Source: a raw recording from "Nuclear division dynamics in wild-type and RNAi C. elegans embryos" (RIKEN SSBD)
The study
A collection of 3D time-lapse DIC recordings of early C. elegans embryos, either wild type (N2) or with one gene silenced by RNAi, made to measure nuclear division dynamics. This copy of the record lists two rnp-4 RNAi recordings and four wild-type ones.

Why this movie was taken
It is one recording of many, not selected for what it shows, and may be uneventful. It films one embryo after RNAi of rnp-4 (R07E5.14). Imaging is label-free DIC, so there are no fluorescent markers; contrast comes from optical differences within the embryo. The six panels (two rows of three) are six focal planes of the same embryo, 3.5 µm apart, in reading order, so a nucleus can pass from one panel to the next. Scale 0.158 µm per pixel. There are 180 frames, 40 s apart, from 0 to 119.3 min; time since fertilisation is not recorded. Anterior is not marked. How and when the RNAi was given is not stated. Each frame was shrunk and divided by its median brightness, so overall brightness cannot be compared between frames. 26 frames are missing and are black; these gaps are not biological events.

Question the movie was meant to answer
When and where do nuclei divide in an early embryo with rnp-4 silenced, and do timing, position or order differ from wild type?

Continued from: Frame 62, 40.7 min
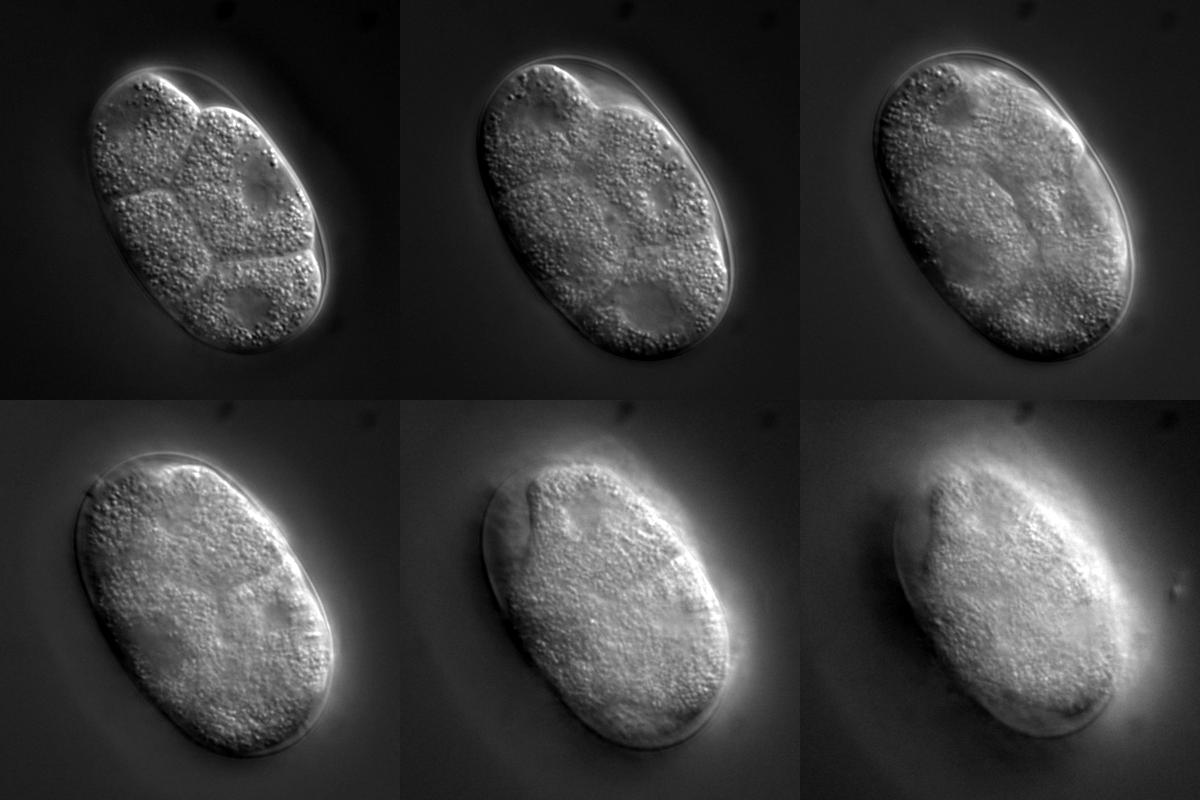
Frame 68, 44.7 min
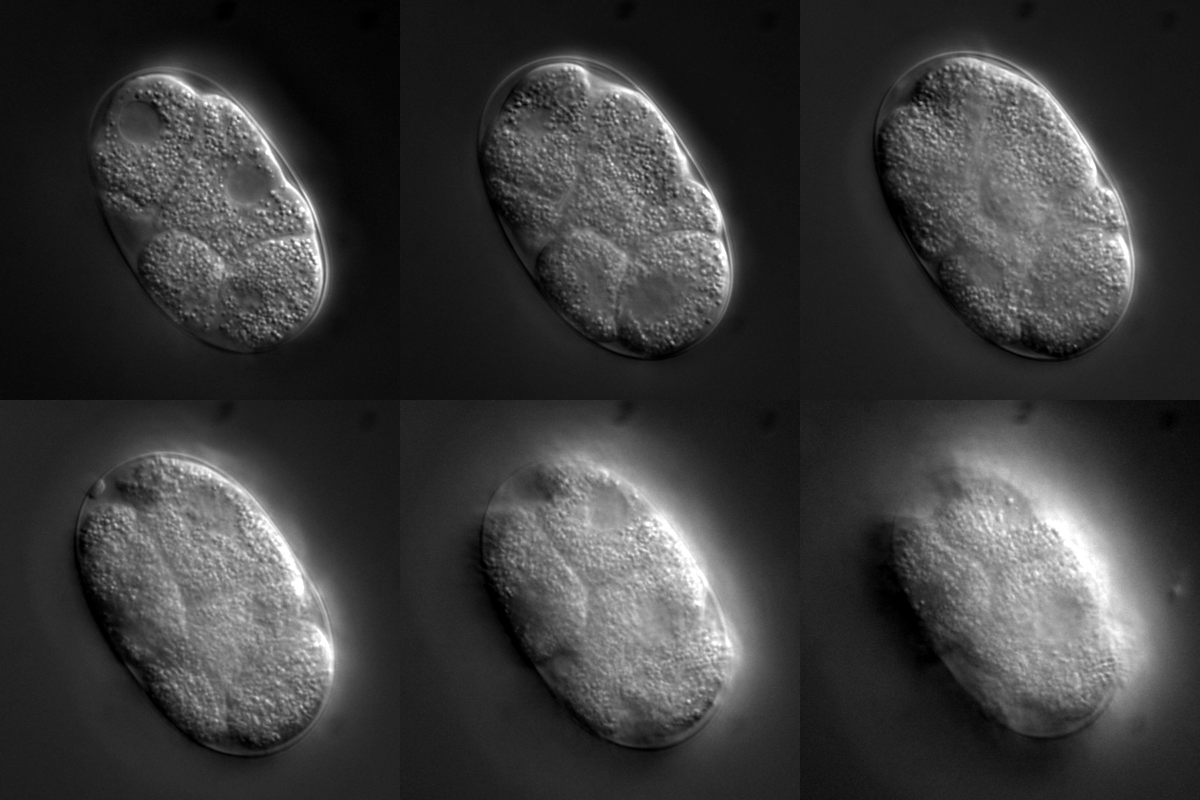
The embryo has probably reached the seven-cell stage: four AB granddaughters, two EMS daughters, and P2 still undivided. By 42.7 min sharp round nuclei have re-formed in the upper parts of ABa and ABp. Matching clear nuclei lie in the deeper planes by 44.7 min, supporting completed left–right divisions and agreeing with the earlier spindle reading.

EMS then cleaves. Its ventral flank indents by 43.3 min, and by 44.7 min a rounded, probable E cell sits against P2. Its probable sister, MS, lies farther anterior and deeper, having filled the ventral gap beside the ABa daughters. In wild type, P2's Wnt and Src signals orient the EMS spindle and specify E on the P2 side; this arrangement fits, although fate cannot be read from DIC.

P2's nucleus stays large through about 44.0 min, then looks smaller and less distinct, possibly entering mitosis. The order AB pair, then EMS, then P2 is preserved, so no clear rnp-4 RNAi effect appears.

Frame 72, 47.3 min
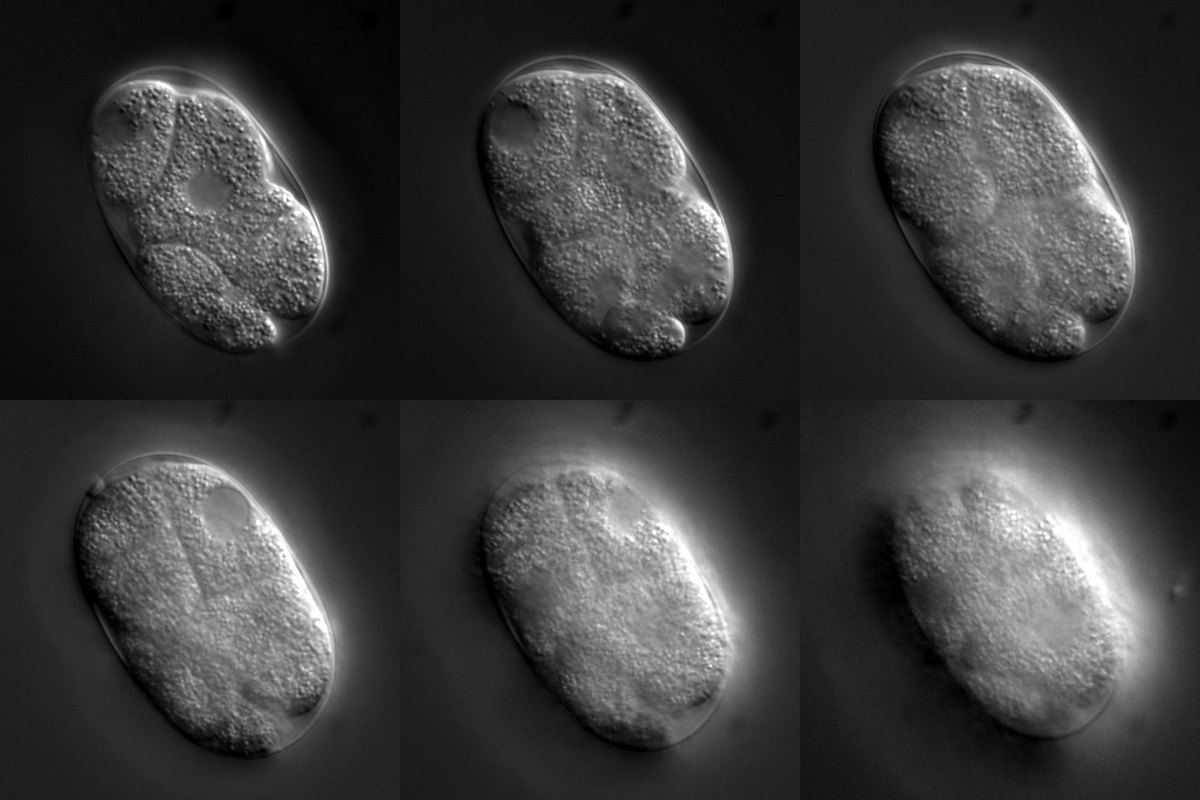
The embryo has probably reached the eight-cell stage, because P2 has now divided. A cleft opens on its posterior surface by 46.7 min, and by 47.3 min a deep furrow separates a small cell at the posterior pole, tucked against E, from a larger dorsal cell. These fit P3 and C. The unequal sizes suggest that P2 kept cortical polarity and displaced its spindle, as in wild type, where PAR polarity reorients so that P3 lies beside E. The furrow is still fresh, so abscission cannot be judged. P2 cleaves about 3 min after EMS, which supports the earlier reading of mitotic entry.

The AB granddaughters remain in interphase with large, clear nuclei. In the uppermost plane, the ABp daughter spreads ventrally between the ABa daughter and E, and its nucleus moves from the dorsal edge to mid-cell. This resembles wild-type ABpl repositioning, although left–right identity depends on the focal order. Division order and asymmetry still show no clear rnp-4 RNAi effect.

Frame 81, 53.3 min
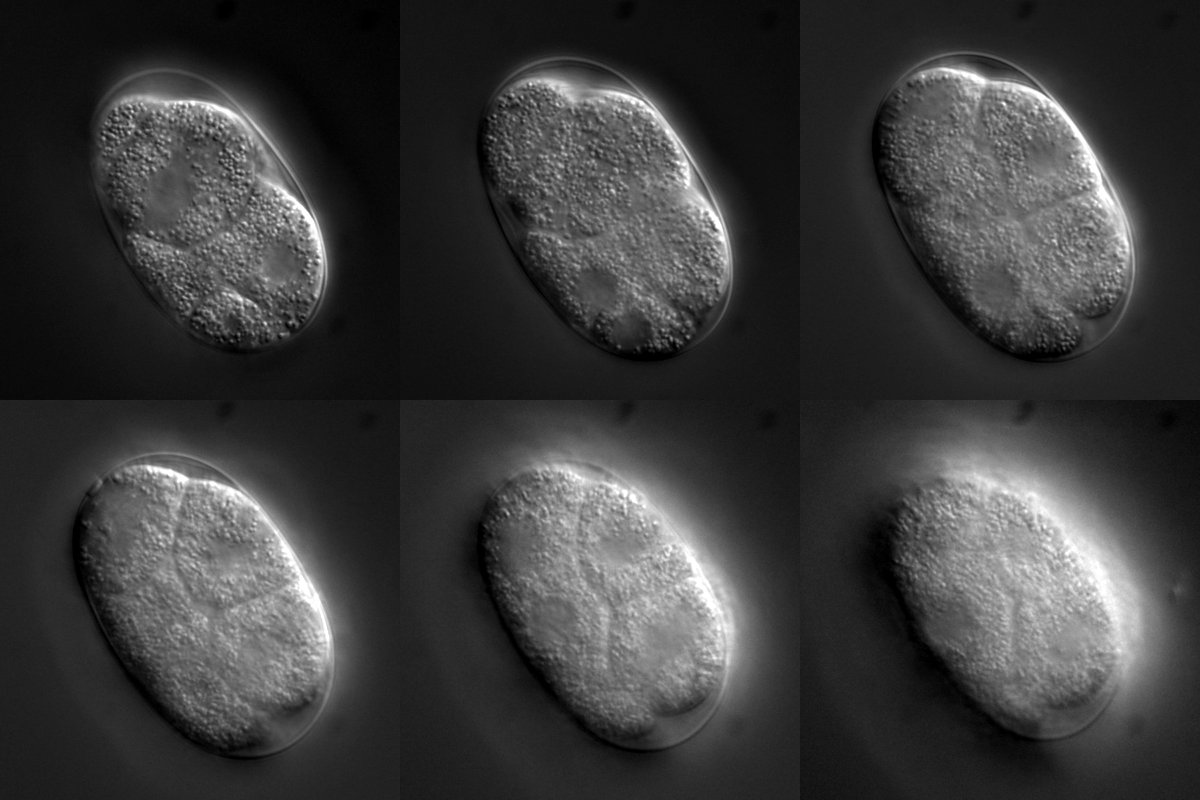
The four AB granddaughters are entering mitosis nearly together, while C, E, MS and P3 remain in interphase. The upper ABp daughter and both ABa daughters keep distinct nuclei to about 50.7–51.3 min. Between 52.0 and 53.3 min these become diffuse or irregular clear patches, so their envelopes are probably breaking down. The upper ABp daughter's patch has elongated, suggesting spindle assembly, but no furrow is visible. The deep ABp daughter probably keeps step: its large, clear nucleus is visible through about 51.3 min and has become a vague patch by 52.7–53.3 min, while the neighbouring MS nucleus at the same depth stays clear. This comes about 15 min after the previous AB breakdown, close to the wild-type cycle.

C's nucleus re-forms from a faint patch at 49.3 min to a clear disc by 51.3 min, and smaller nuclei appear in P3 and E. The C–P3 cleft closes in the uppermost plane as the sisters spread together; P3 later bulges rounded there.

The AB cells round up, reopening the anterior gap and sharpening deeper boundaries, as mitotic cortical tension would predict. Lineage order still shows no clear rnp-4 RNAi effect.

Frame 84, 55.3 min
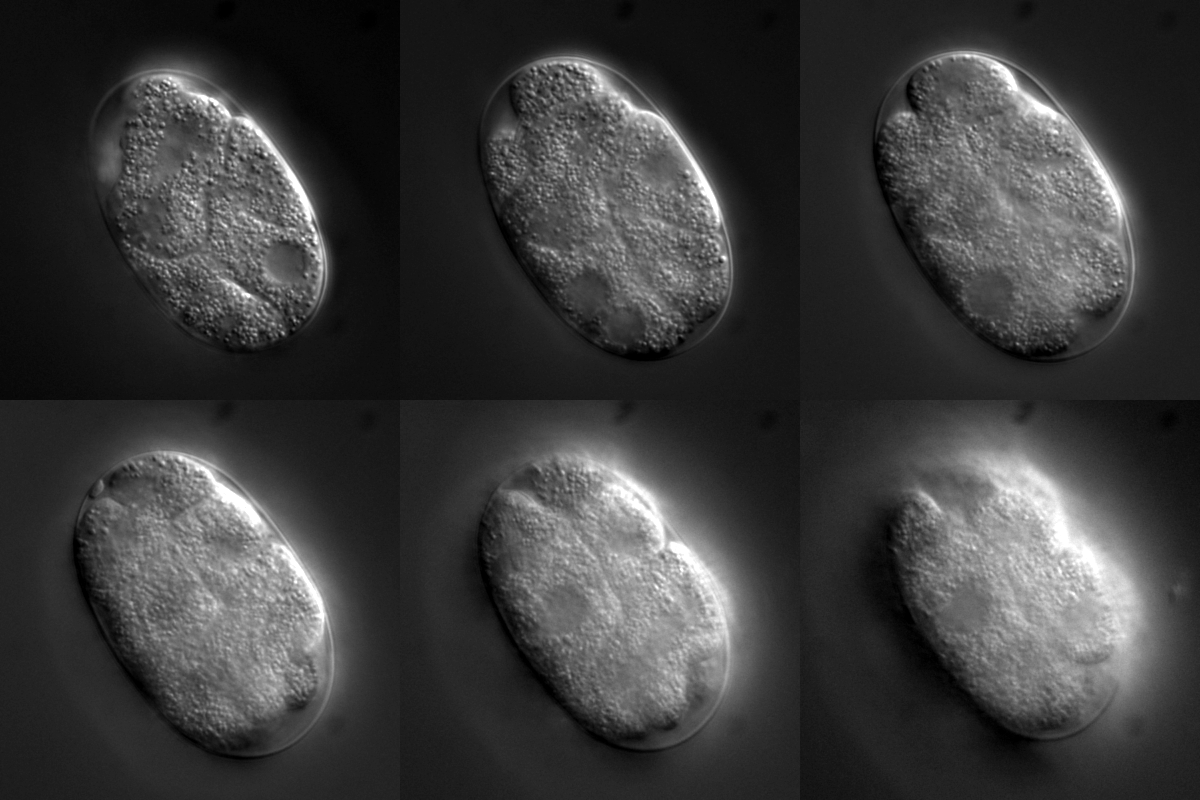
The four AB granddaughters have moved from nuclear breakdown into cytokinesis, taking the embryo toward the 12-cell stage (eight AB cells plus MS, E, C and P3). By 54.7 min new boundaries and a notch partition the upper AB territory, with a fresh lobe on the dorsal flank just anterior to C. By 55.3 min an anterior cell bulges forward, set off by deep clefts on both sides, and deeper planes show new indentations on the anterior-ventral and dorsal flanks. The spread of these clefts suggests nearly synchronous division, but completion cannot be confirmed in every cell, and individual daughters cannot be assigned reliably.

C, E, P3 and MS stay in interphase. C's nucleus becomes a sharper disc, while P3's now lies clear beside E's, consistent with continued nuclear import. C's notch with its new AB neighbour has flattened by 55.3 min, probably as the cells adhere.

AB's lead persists, so rnp-4 RNAi still has no clear effect on division order.

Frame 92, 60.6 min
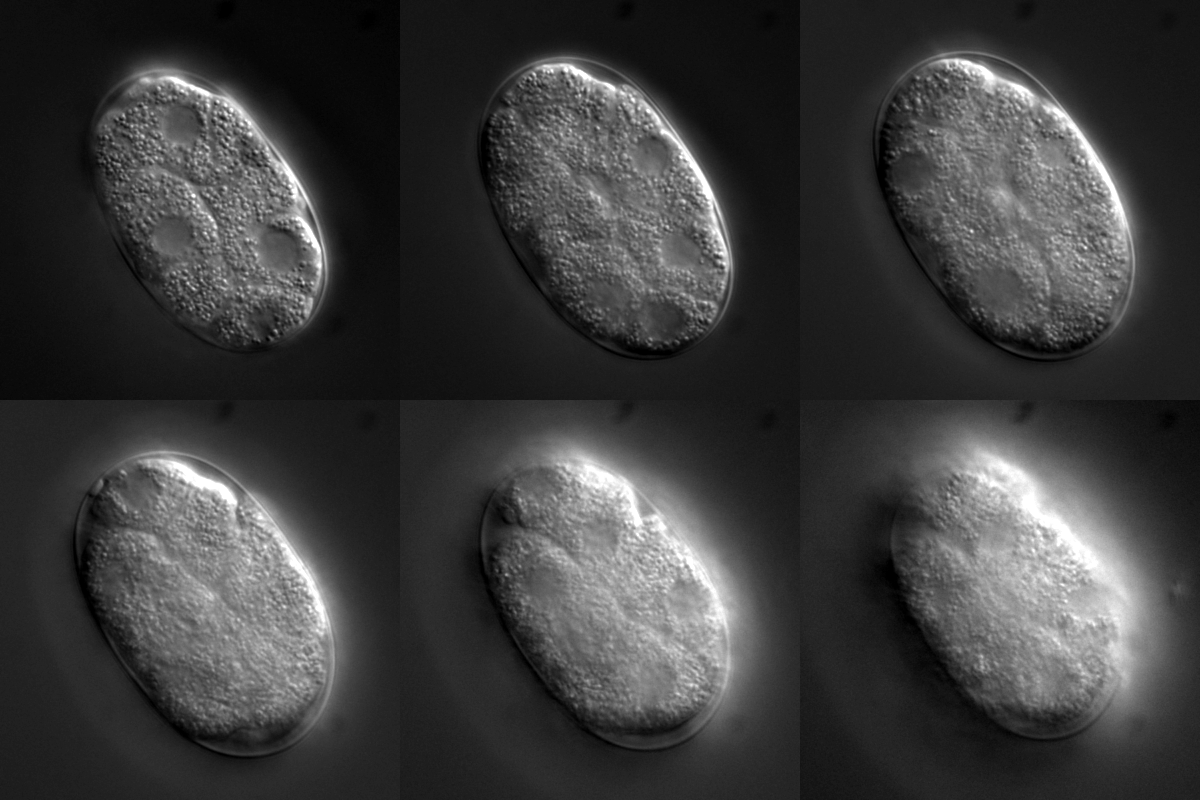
The newest AB cells have left mitosis and entered interphase, supporting the earlier reading of a completed AB round. In the uppermost plane, an anterior AB cell and its ventral neighbour regain visible nuclei by about 57.3 min. These become sharper, granule-free discs by 60.6 min, as import probably refills them. Another nucleus clears on the dorsal side just below, and one lies ventrally deeper. I cannot identify all eight AB nuclei, so the 12-cell count remains inferred.

The anterior AB cells also lose their rounded shape and spread, filling most of the anterior gap and its clefts. This fits falling mitotic cortical tension and renewed adhesion, though a deeper dorsal notch persists.

C and P3 keep clear nuclei. E's nucleus is sharp until about 58.7 min, then appears broader, fainter and deeper, which could mean mitotic entry or movement out of focus. The notch beside C reopens at 60.6 min, perhaps because C is rounding, but its intact nucleus argues against division yet. rnp-4 RNAi shows no clear effect.

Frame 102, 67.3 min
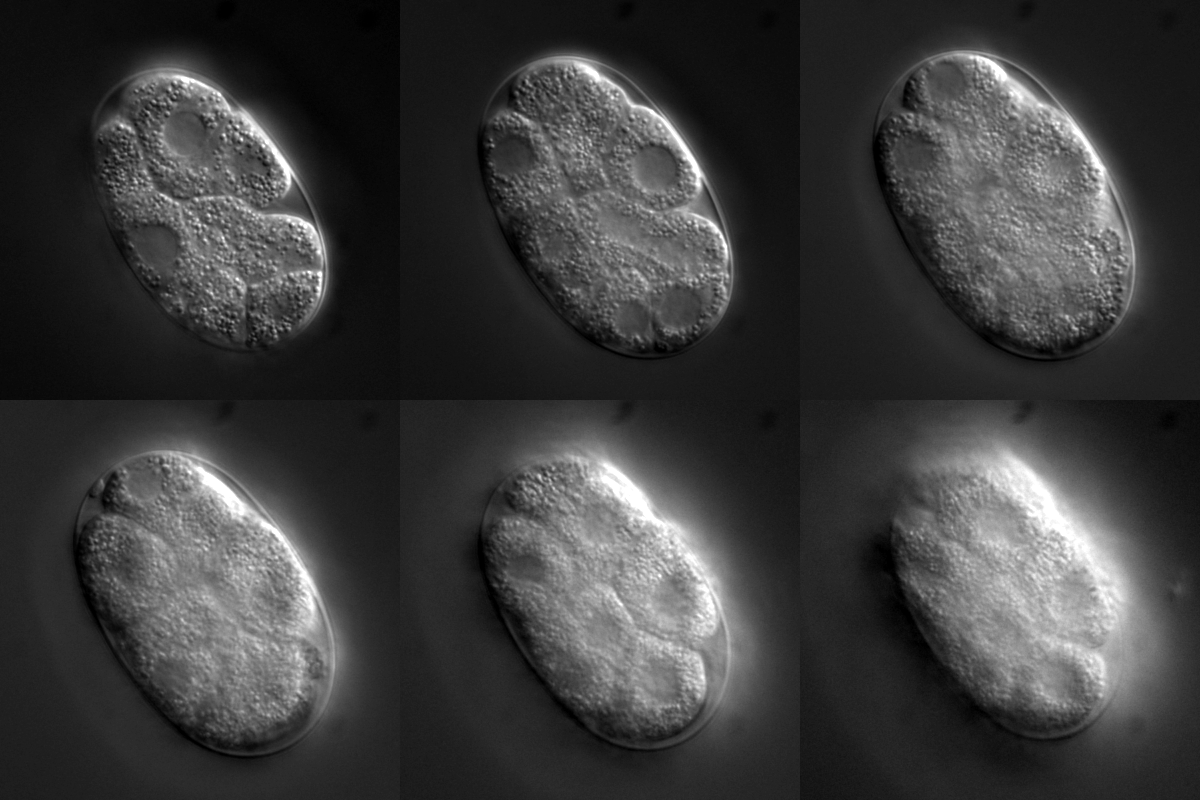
E and MS, and then C, take their turn at mitosis while the AB cells stay in interphase. E's broad, faint nucleus does not return as a single disc. Instead, a smaller nucleus clears beside P3's by about 62 min and a boundary sharpens between them, which fits the posterior E daughter, Ep. A second clear nucleus appears deeper on the ventral side, just anterior to it, by about 65–67 min and is probably the other E daughter, Ea. A brief ventral notch near 62 min, in deeper planes, may be the E or MS furrow. Two further clear patches lie deeper and farther anterior and may be MS's daughters, but they are too blurred to be sure, so the MS division remains inferred.

C follows. Its nucleus is still a disc at about 64.7 min, broadens by 65.3 min, and by 66.0–67.3 min is an elongated granule-poor band, probably a metaphase or anaphase spindle. No furrow has cut through C yet. The cleft between C and its AB neighbour deepens, consistent with mitotic rounding.

Several AB nuclei are now large and sharp, suggesting late interphase; P3's stays intact. E/MS before C, with P3 lagging, matches wild type, so rnp-4 RNAi still shows no clear effect.

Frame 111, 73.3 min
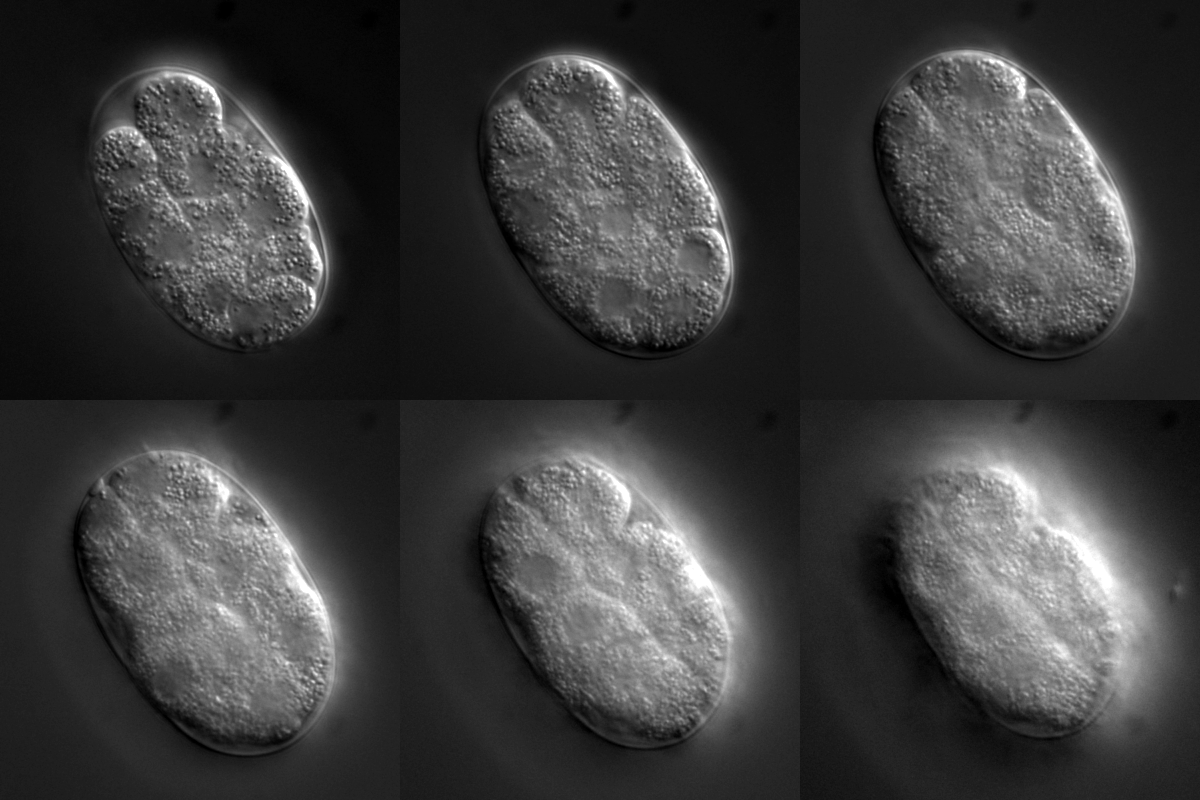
C completes its division first, and the eight AB cells then enter mitosis together. C's spindle band resolves by 69.3 min into an inner, more anterior daughter and a lobe on the dorsal-posterior surface, separated by a new boundary. By 73.3 min both have clear nuclei, so they have returned to interphase.

The AB nuclei are large through about 71.3 min, start to blur by 72.0 min, and by 73.3 min are diffuse patches with granules crowding in, both in upper planes and in the deep posterior cell. The envelopes probably break down almost synchronously, about 20 min after the last AB breakdown, the lengthening expected in wild type. The anterior cells round up and open deep clefts, probably from mitotic cortical tension, though early furrows are possible.

Four nuclei outside the AB lineage stay clear through this breakdown: two along the posterior ventral side, the E daughters, and two deeper and farther anterior, probably the MS daughters. With eight AB cells, two C daughters and P3, that supports a count of about 15 cells and the inferred E and MS divisions.

P3 keeps a clear zone, but a fresh posterior notch at 73.3 min may mark rounding or division. rnp-4 RNAi still has no clear effect.

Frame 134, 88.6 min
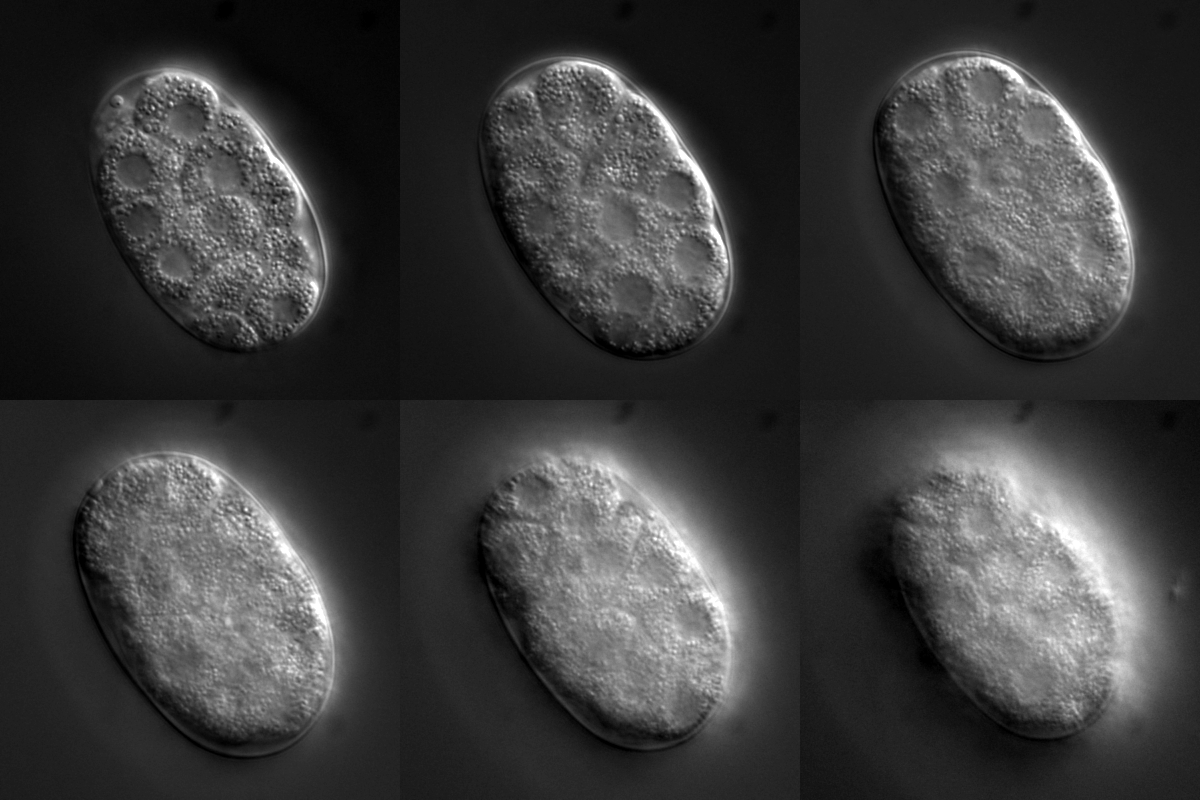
The AB cells have finished another division round and are back in interphase. Between 73.3 and 78.6 min their diffuse mitotic patches give way to more numerous, smaller round nuclei. These sharpen by 81–83 min and are mostly large, granule-free discs by 88.6 min, as import probably refills them. None of the traceable AB nuclei has broken down again about 15 min after the last breakdown, which fits the lengthening AB cycle.

P3 has divided too: by about 77–78 min boundaries set off a small, granule-rich cell at the posterior pole beside a larger dorsal one, presumably P4 and D, although the cleavage itself fell in a recording gap.

The two deep nuclei taken as MS daughters stay clear through the AB mitosis, then lose their discs between about 83 and 87 min, so these cells probably divide about 24 min after MS did. That would give about 26 cells. The E daughters do not follow: both keep clear nuclei to 88.6 min. In wild type Ea and Ep have a much longer cycle than the MS daughters, about 42 against 22–24 min (PMC4152275), and this delay is the first sign here of E behaving as gut precursor. Wild-type Ea and Ep start to move inside at the 26-cell stage (PMC3583717); here they are still near the ventral side. rnp-4 RNAi still shows no clear effect on division order.

